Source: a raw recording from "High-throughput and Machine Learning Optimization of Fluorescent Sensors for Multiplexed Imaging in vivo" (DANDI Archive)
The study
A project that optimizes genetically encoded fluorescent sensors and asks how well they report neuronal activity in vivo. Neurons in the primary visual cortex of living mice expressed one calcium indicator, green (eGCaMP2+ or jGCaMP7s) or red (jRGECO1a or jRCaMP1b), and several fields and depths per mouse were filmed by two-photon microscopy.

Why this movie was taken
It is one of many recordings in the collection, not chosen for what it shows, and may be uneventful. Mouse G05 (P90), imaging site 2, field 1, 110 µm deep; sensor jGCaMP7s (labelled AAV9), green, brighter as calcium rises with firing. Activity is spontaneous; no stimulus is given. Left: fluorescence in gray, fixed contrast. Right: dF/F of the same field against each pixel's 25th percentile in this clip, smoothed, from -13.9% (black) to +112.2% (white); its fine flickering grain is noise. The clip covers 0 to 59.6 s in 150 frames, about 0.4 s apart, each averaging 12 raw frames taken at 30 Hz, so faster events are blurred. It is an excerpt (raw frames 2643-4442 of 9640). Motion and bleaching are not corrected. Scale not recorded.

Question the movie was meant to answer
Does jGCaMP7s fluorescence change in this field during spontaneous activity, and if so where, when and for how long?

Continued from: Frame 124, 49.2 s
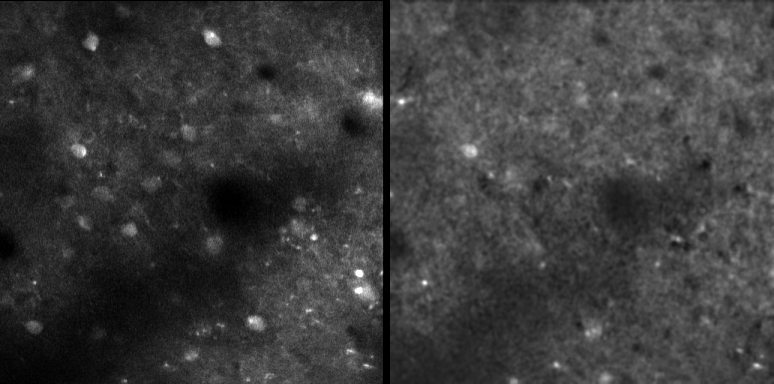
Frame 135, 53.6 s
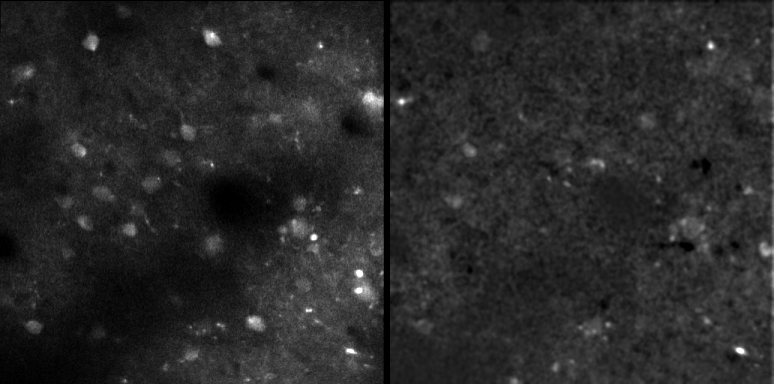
The shared bout crests at about 50.4 s and wanes in steps. Neuropil dF/F reaches 28%, drops to 18% at 50.8 s, then hovers between about 12 and 21% until 53.2 s and is still 7% at 53.6 s. The common drive to many axons and dendrites probably waned unevenly over almost 5 s, the most prolonged bout of the clip so far.

The soma left of the vessel joins late: it jumps at 50.4 s, holds near 100% until 51.6 s and fades over the next 2 s. It probably spiked late in the bout, and slow sensor unbinding sets the tail. A neighbour below it peaks at 52.4 s and is already weaker by 53.6 s.

As the neuropil wanes, an upper-right punctum and a very bright lower-right one switch on at 51.6 s and persist, while a short process at the vessel's upper rim peaks near 52.8 s. These may be independently active neurites. A right-hand cluster soma jumps at the same moment as the two puncta and decays over about 2–3 s, as expected of a calcium transient. A small focal shift could link the three onsets, though neighbouring cells do not move.

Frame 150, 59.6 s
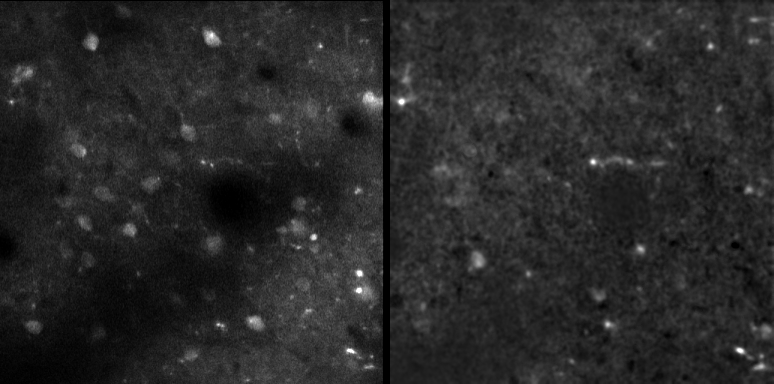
The cortex falls largely quiet for several seconds, then weak shared input flickers as the clip ends. Neuropil dF/F drains below its baseline by 54.8 s and again at 56.8 s, with only small rises between, then lifts to 6% at 58.0 s and 7% at 59.6 s, mainly in the upper and left tissue. Calcium is probably re-entering many axons and dendrites, though far less than in the strong bouts.

A dim soma below and left of the vessel rises weakly at 57.6–58.0 s and jumps at 59.6 s, so it probably spiked. The soma left of the vessel recovers slightly from 57.6 s. A lower-left punctum switches on at 54.4 s, peaks near 54.8 s and fades over about 3 s during the quiet, and the upper-right punctum brightens again at 58.0 s, fitting independent activity in boutons or dendrites.

The short process at the vessel's upper rim now shows as part of a longer beaded neurite, which lights up by 56.0 s, strengthens from 58.4 s and is longest at 59.6 s. Calcium is probably rising along it, separately from most of the tissue, although slight focal drift could also reveal more of its length.

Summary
Superficial visual cortex neurons combine shared input with sparse local firing. When they spike or receive input, calcium enters and brightens jGCaMP7s, then extrusion and slow sensor unbinding shape a decay of seconds. Neuropil was already raised at 0 s and then rose in irregular bouts, cresting near 3.6, 4.8, 7.2, 8.4, 16.4, 20.8, 26, 31, 36, 43, 46 and 50.4 s, with weak rises at 14.4, 58.0 and 59.6 s. Crests reached about 15–35% dF/F, most bouts lasted about 1–4 s, and quiet spells separated many of them, as near 10–13 and 38–42 s. Bouts weighted different regions, lower right at 4.4 s and upper right at 20.8 s, which favours calcium entry over a global brightness change; the dark vessel adds little, since dim areas are damped in dF/F.

Few somata joined any bout. One soma left of the vessel faded smoothly to neuropil level by 12 s, fired briefly with the 16.4 s bout, then joined every strong bout from 20 to 51 s and outlasted them, probably through spiking and slow unbinding. Its early "dip" reflects a quiet cell measured against a baseline raised by its later activity. Small neurites and possible boutons brightened independently, including the curved process.

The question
Yes. Fluorescence clearly changes without a stimulus at three scales: neuropil for about 1–4 s (high at 25.2 s, low at 9.2 s), selected somata for about 1.5 s to several seconds (left soma at 25.2 and 42.4 s), and neurites or puncta for under 1 s to several seconds (lower-right punctum at 9.2 s, vessel-rim neurite at 56–59.6 s). Changes spread over most tissue outside the vessel and shadow.

The tissue shows no sideways movement that would explain these signals, and most cells stay visible throughout. Slow focal drift cannot be excluded without a structural marker, so the smallest signals remain uncertain. Averaging hides fast events, and fluorescence alone cannot give spike counts.

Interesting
First, neuropil bouts recruit few somata: among 36 scored, no more than 6 clearly exceeded their surroundings at any crest. Shared input may often stay below spike threshold here, or its axons may come from elsewhere. In layer 2/3 of mouse V1, neuropil fluctuations are far more coherent than those between cells, more so under light anaesthesia than in quiet wakefulness, and may largely reflect presynaptic axons [PMC5519560]. The bouts are fairly certain, their cause is not. Filming with pupil, running and local field potential recordings would test links to brain state.

Second, the left soma changes from quiet to repeatedly active, its fluorescence between bouts rising about threefold while the quiet levels of several neighbours changed by roughly a quarter or less. It may have become strongly coupled to population input, though with varying strength and delay: in the last strong bout it jumps only at 50.4 s, more than a second after the onset. I am moderately confident. A structural marker and cell-attached recording would test this.

Third, the curved process switches on at 5.6, 12.4, 18.8 and 22.0 s, each time while the neuropil is low or collapsing, and peaks at 23.2–23.6 s in a lull. This suggests a separately driven axon or local dendritic calcium. Confidence is moderate. Volumetric imaging with a calcium-insensitive marker would trace its parent cell and rule out focal drift.

